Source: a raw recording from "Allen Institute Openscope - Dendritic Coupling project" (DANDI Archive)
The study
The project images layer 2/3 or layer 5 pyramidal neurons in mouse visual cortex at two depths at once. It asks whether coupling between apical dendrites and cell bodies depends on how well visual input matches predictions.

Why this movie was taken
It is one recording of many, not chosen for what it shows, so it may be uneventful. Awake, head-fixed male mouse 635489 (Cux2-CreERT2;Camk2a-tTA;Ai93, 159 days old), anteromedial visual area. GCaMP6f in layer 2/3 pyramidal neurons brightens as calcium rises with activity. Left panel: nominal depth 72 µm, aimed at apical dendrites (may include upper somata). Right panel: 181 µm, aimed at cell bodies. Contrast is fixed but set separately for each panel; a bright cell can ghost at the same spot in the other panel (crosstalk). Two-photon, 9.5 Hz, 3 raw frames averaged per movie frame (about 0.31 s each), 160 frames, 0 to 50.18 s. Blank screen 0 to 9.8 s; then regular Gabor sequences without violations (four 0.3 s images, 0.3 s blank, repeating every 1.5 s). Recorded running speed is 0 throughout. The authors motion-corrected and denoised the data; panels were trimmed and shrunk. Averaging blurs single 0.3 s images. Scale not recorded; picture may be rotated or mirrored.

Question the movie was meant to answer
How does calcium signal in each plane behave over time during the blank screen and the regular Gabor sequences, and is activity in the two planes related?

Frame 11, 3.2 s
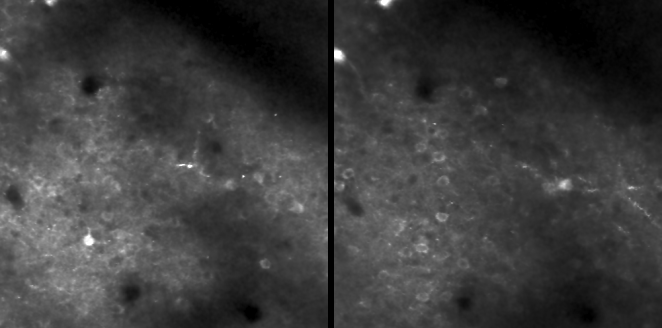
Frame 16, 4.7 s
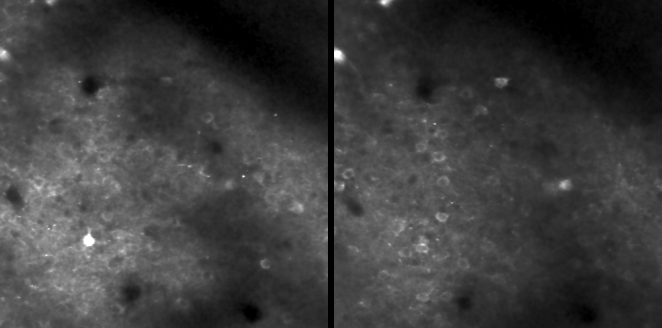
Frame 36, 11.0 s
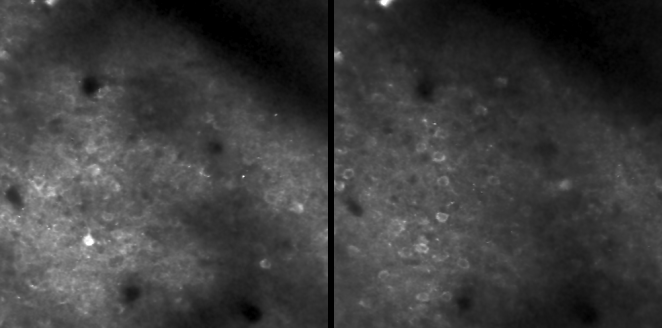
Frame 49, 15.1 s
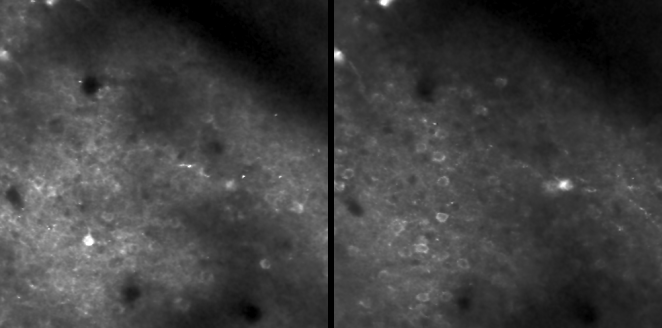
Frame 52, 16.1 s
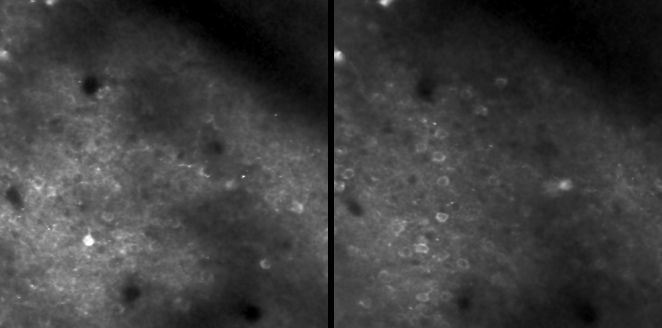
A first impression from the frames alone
Seven of seven strong deep-soma bursts light the same laterally offset shallow dendrite. Seen: the deep soma, nearby deep dendrites and the same shallow branch brighten together near 3.2, 15.1, 17.0, 21.5, 24.3, 29.7 and 34.1 s. One of these bursts falls under the blank screen. The shallow branch lies away from the soma's ghost and, by the notes' measurement, changes more than the deep tissue beneath it, so simple crosstalk fails. Inference: one tilted arbor is the simplest reading; two reliably co-active cells remain possible.

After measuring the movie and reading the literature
One neuron's body and upper branch light together
In one mouse brain cell, seven of seven strong bursts also lit a thin branch in an imaging plane about a tenth of a millimetre higher and off to one side, most likely because both belong to one slanting neuron, though their physical connection was not seen.

The test that would settle this, tracing the branch to the cell body in a z-stack, could not be run. What follows concerns one cell body and one branch in one mouse.

The deep cell body fires seven strong calcium bursts. In seven of seven, a fine process in the shallower plane, about 45 pixels to the side, brightens in the same third-of-a-second frame, and it has no other clear event. Shifting one record against the other matches at most three of seven. One burst falls under the blank screen, so the Gabor images are not required.

The main worry is optical bleed-through. The cell body ghosts upward with a slope near 0.29, but at the branch the shallow signal changes twice as much as the deep signal beneath it. After unmixing, the ghost loses its correlation (0.08) while the branch keeps 0.77, for any assumed bleed up to 1.0 and with clipped pixels removed. Some deep signal under the branch is probably the branch's own ghost. Averaging and denoising could hide short delays but would not readily draw the same branch in two sessions.

The best explanation is one slanting pyramidal neuron. The branch follows a deep dendrite on the other side of the cell body, even with the cell body's signal removed (partial r 0.86). In the one clear event of the next day's movie the pair lights again, the branch about 8 pixels further out in a slightly shallower plane. Two co-active cells remain possible: some local synchrony exists, though a very active neighbour comes within two frames of a strong burst in only three of its seven onsets.

Several results cut against perfect coupling. The cell body had nine events, and in the two weak ones the branch rose only to about its noise. Within the seven strong bursts the two amplitudes are not significantly related (r=0.65, p=0.12). A second shallow patch is almost silent in the first burst, and one deep dendrite in two others; branch differences or slight focus drift could explain this. Mechanism is untested: spikes travelling back, dendritic spikes and shared input would look alike here.

The record reports no result and I found no paper from this dandiset. The general finding is known: in layer 2/3 of awake mice, with the same reporter, most dendritic transients coincide with global events (PMC6821494), and weak somatic events fade toward the tuft in layer 5 (PMC6974354). What remains is a clean example in another area, useful as a positive control. Day 146 gave no event to test, and other mice were not resolved.

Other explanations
1. Two reliably co-active cells, about 11%. For: population synchrony exists; a very bright cell at the top edge has 3 of 7 onsets within two frames of a strong burst (random expectation 1.6). Against: only 1 of 7 is within one frame, its zero-lag r is 0.18 with 5.6% of shifts as high, and its amplitudes do not follow the branch (r=-0.43). The branch matches 7 of 7, and the pair recurs next day. Not excluded without a z-stack.

2. Optical crosstalk, about 1%. Shallow/deep slope 2.1 at the branch; correlation unchanged for assumed bleed up to 1.0. It fell to 0.38 only at an assumed bleed of 2.0, far above any measured deep-to-shallow slope. In the reverse direction, part of the deep signal under the branch is probably a ghost of the branch (slope 0.44 against roughly 0.1-0.2 for most other shallow structures).

3. Motion, focus change or global brightening, about 1% for the main event; it remains a live rival for the varying second patch, because local texture correlations range 0.87-0.96.

4. Denoising or frame averaging, about 2%. Averaging three frames hides lags up to about 0.3 s, and the authors' denoiser could blur timing; neither easily makes a fixed fine branch that recurs in another session.

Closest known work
Nearest: PMC6821494, opened in passages. Kerlin et al. 2019, awake mouse motor cortex, L2/3 and L5, Ai93 GCaMP6f: most dendritic transients coincide with global events. Same: L2/3, same reporter, soma-dendrite coincidence. Differs: reconstructed dendrites, task, area.

PMC6974354, opened in passages. Francioni et al. 2019, awake mouse V1, soma, trunk and tuft in planes up to 170 um apart: nearly all tuft events appear in the soma, and about 40% of somatic events, mostly small, attenuate toward the tuft. Same: strong coupling and loss of weak events. Differs: layer 5, traced cells, GCaMP6s.

PMC8979587, opened in passages. Landau et al. 2022, slices: L2/3 branches differ in spike-evoked calcium. Same: possible basis for branch differences. Differs: in vitro.

Waters et al. 2003 seen only in reference lists, not opened.

Left as new: only a further example, in area AM, with paired planes.

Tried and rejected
Ghosting (slopes, unmixing, and a sweep of assumed bleed). Clipping. Motion. Chance coincidence. Shared population activity as the whole cause. In the next-day movie, an apparent branch-only event at frames 27-28 was a separate soma-like shallow object at about x 196, y 162 included in the first region. The automated screen for similar pairs was too unspecific to count repeats. A branch-specific failure in burst 1 could not be separated from a focus change.

